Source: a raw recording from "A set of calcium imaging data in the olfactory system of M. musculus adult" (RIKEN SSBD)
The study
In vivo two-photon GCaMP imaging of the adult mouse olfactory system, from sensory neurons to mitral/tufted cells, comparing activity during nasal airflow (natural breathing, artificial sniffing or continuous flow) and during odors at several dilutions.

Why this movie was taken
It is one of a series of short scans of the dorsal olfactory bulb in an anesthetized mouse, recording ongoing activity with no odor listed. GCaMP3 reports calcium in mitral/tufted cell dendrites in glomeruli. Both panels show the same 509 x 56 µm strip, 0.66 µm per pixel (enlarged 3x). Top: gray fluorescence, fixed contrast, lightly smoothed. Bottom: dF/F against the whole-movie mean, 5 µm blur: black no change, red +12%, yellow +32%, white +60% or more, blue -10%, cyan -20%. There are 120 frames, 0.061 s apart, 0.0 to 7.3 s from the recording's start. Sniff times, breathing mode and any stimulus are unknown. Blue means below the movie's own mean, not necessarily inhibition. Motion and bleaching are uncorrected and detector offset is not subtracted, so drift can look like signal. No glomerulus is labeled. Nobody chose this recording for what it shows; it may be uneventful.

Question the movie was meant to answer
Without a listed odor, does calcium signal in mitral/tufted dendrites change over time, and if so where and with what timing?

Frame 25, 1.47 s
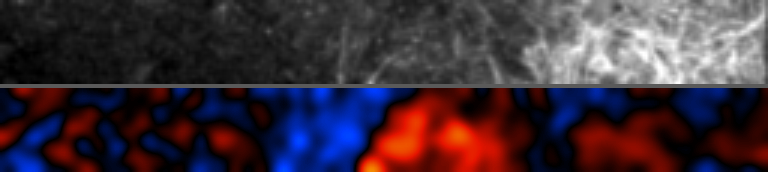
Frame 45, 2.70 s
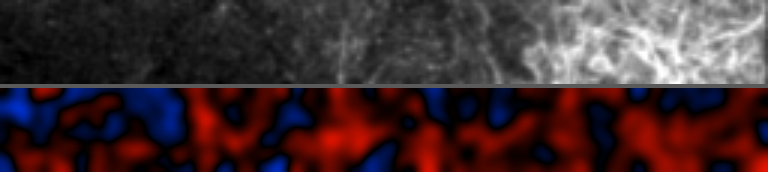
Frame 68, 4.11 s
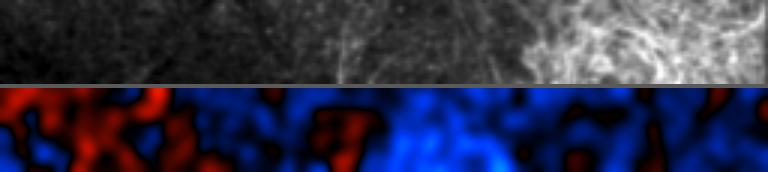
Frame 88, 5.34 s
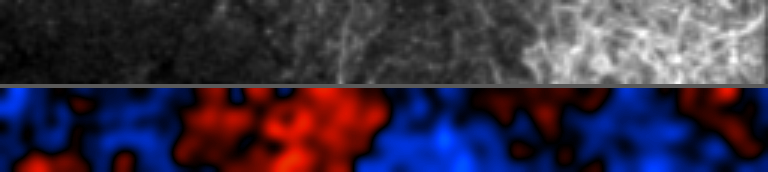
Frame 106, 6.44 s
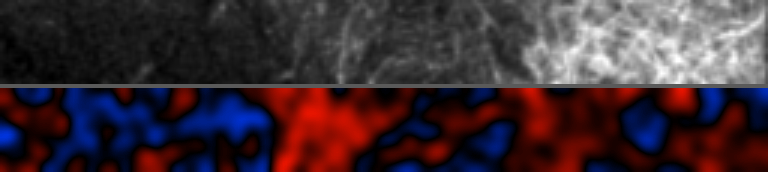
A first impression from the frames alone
The core seems to follow breaths only while its calcium is raised. Seen: after the burst, the core carries pulses at 1.66, 1.96 and 2.33 s in step with the margin. In its low states at 3.8-4.1 and 6.8-7.2 s it hardly changes while the margin completes its swings. Inference: a slow excitability state in the tufts, or tonic periglomerular inhibition, may gate how much breath-driven input reaches calcium channels. Indicator nonlinearity could also do this, because GCaMP3 reports small increments poorly from a low baseline. Few cycles are available in each state.

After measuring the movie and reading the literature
Dim glomerulus patch misses some breathing-rate cycles
In one anesthetized mouse, a dim patch of smell-circuit dendrites failed to follow 5 of 18 breathing-rate cycles that its surroundings followed, but it also responded in 6 of 9 cycles that began from low calcium, so raised calcium is not required.

The claim's deciding test partly came out against it. If raised calcium were needed for the dim core to follow the rhythm, low-level cycles should fail. In this one movie 6 of 9 low-level cycles had a clear core pulse, against 7 of 9 high-level cycles. Three tests could not be run: alignment to a breathing trace, a linear indicator, and imaging of sensory input. The cause is therefore untested.

What is seen is simpler. The margin and bright area oscillate near 2.7 Hz, plausibly breathing. The core follows in 13 of 18 cycles and is weak in 5, including those the first reader named at 3.7-4.4 and 6.7-7.05 s. Its halves agree (reliability 0.95), and the bright area is never weak (0 of 18 at zero lag).

Rechecking changed my first account twice. Allowing a two-frame timing shift removed two skips and raised the relation between prior level and gain from rho 0.09 (p 0.74) to 0.44 (p 0.07), or 0.37-0.54 with other windows. A graded dependence thus remains possible; it is absent in two other movies (0 of 24 blocks). And slow summation, which I had preferred, failed its tests: core gain did not predict the change in level (rho 0.13, p 0.61).

One lead remains. Four of five cycles overlapping slow rises in a dark patch at the far left are weak, against 1 of 13 others; 0 of 104 circular shifts give so large a contrast, and the bright area is unchanged. Against it, the choice was post hoc, one event cycle is not weak and one weak cycle has no event, the continuous correlation weakens after 2.4 s (p 0.09-0.18), and equally negative block pairs occur in 3 or 4 of 90 in each movie. It is an association, not shown inhibition.

Could processing have produced this? Unsubtracted offset and division by the whole-movie mean rescale the core but cannot remove single pulses; gray and dF/F agree (r 1.000). The 5 µm blur and averaging across the strip mix neighboring processes, so unresolved tufts may cancel. Six frames per cycle limit timing, and the stills shown to the first reader omitted many frames; I used all 120. Axial motion and slow drift are not excluded.

The nearest opened paper, PMC3610170, fits anesthetized sniff responses with one amplitude per breath. What is left as new is one resting patch missing 5 of 18 cycles, in one animal's movie. The source paper was not available.

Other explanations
1. Competition with, or a common cause shared with, the dark left patch (x 0-180). For: 4 of 5 event cycles weak against 1 of 13 others; best-lag gain 0.12 against 0.52; permutation p about 0.001 and 0 of 104 circular shifts as extreme; p 0.0008-0.008 over five event thresholds; G unchanged (0.55 vs 0.58); in a joint fit event effect -0.35 (CI -0.55 to -0.13). Against: post hoc; only 5 cycles in about 4 events; the 5.88 s event cycle is not weak and 5.15 s is weak without an event; after 2.4 s continuous correlation is -0.18 to -0.24, p 0.18-0.09; comparable negative pairs (rho < -0.47) occur in 3, 4 and 3 of 90 block pairs in the three movies, and the A-C pairs (-0.46, -0.56) are within that range. No test of causation. About 20%.
2. Level-dependent excitability, graded form: for, best-lag rho 0.44 and joint effect 0.07 per SD (CI 0.00 to 0.15); in main, blocks at x 0 (rho 0.52, p 0.03) and 576 (0.49, p 0.04) show the same, so it is not core-specific. Against, zero-lag rho 0.09 and no repeat. About 15%. Strict gating under 5%.
3. GCaMP3 nonlinearity: cannot account for the 0.31 s failure from a level above the mean, nor a gain of 0.50 from the lowest single-frame starting level at 5.52 s. Could contribute to rival 2; no linear indicator. About 5%.
4. Slow summation: not supported, see above. About 10%.
5. Motion or noise: in-plane excluded at 0.1 px; noise unlikely from split halves; axial motion not testable. About 5%.
6. Input failure or variable sensory drive to this glomerulus alone: untested, no sensory-input imaging. This or another unknown cause takes the remainder, about 45%.

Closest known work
Nearest opened: PMC3610170 (passages): GCaMP2 M/T imaging; anesthetized glomerular traces fit well by one response amplitude per sniff plus summation. Same: sniff-locked M/T pulses. Differs: mainly odor responses; no skipping at rest in the passages read. Left as new: one resting patch missing 5 of 18 cycles while the bright area follows, in one movie.
PMC3432043 (passages): rat intracellular M/T; membrane oscillations depend on excitability, but respiration-related spiking mainly reflects input; oscillations were more prevalent when hyperpolarized. Differs: single cells, injected current.
PMC6597857 (passages): inhalation-linked M/T imaging; detecting suppression depends on fluctuating baseline. Differs: GCaMP6f somata, artificial inhalation.
PMC7378796 (passages): baseline sniff-locking, anesthetized and awake. Differs: inhalation averages in the passages read.
PMC5179112 (passages): input gated by respiratory phase, not calcium level.
PMC6367436, PMC4801895 (abstract openings only): lateral inhibition in the bulb; relevant to rival 1.

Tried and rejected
Strict level gating: rejected, 6 of 9 low-level cycles respond. Several level definitions at zero lag: all non-significant in the core. Level including the pulse: rho 0.43, circular, null 0.48. Slow summation: tested and not supported. Skips at 0.67 and 1.47 s: withdrawn as lag effects. In movie 32, negative zero-lag trough-mean dependence (x 0-130 rho -0.61, p 0.003; x 270-370 rho -0.51, p 0.019), opposite to the claim, uncorrected, with irregular trough detection. Best-lag gain takes a maximum over five lags and so biases gains upward in every region. Not possible here: respiration trace, linear indicator, sensory-input imaging, more cycles of this field, axial motion. Carlson et al. could not be opened.

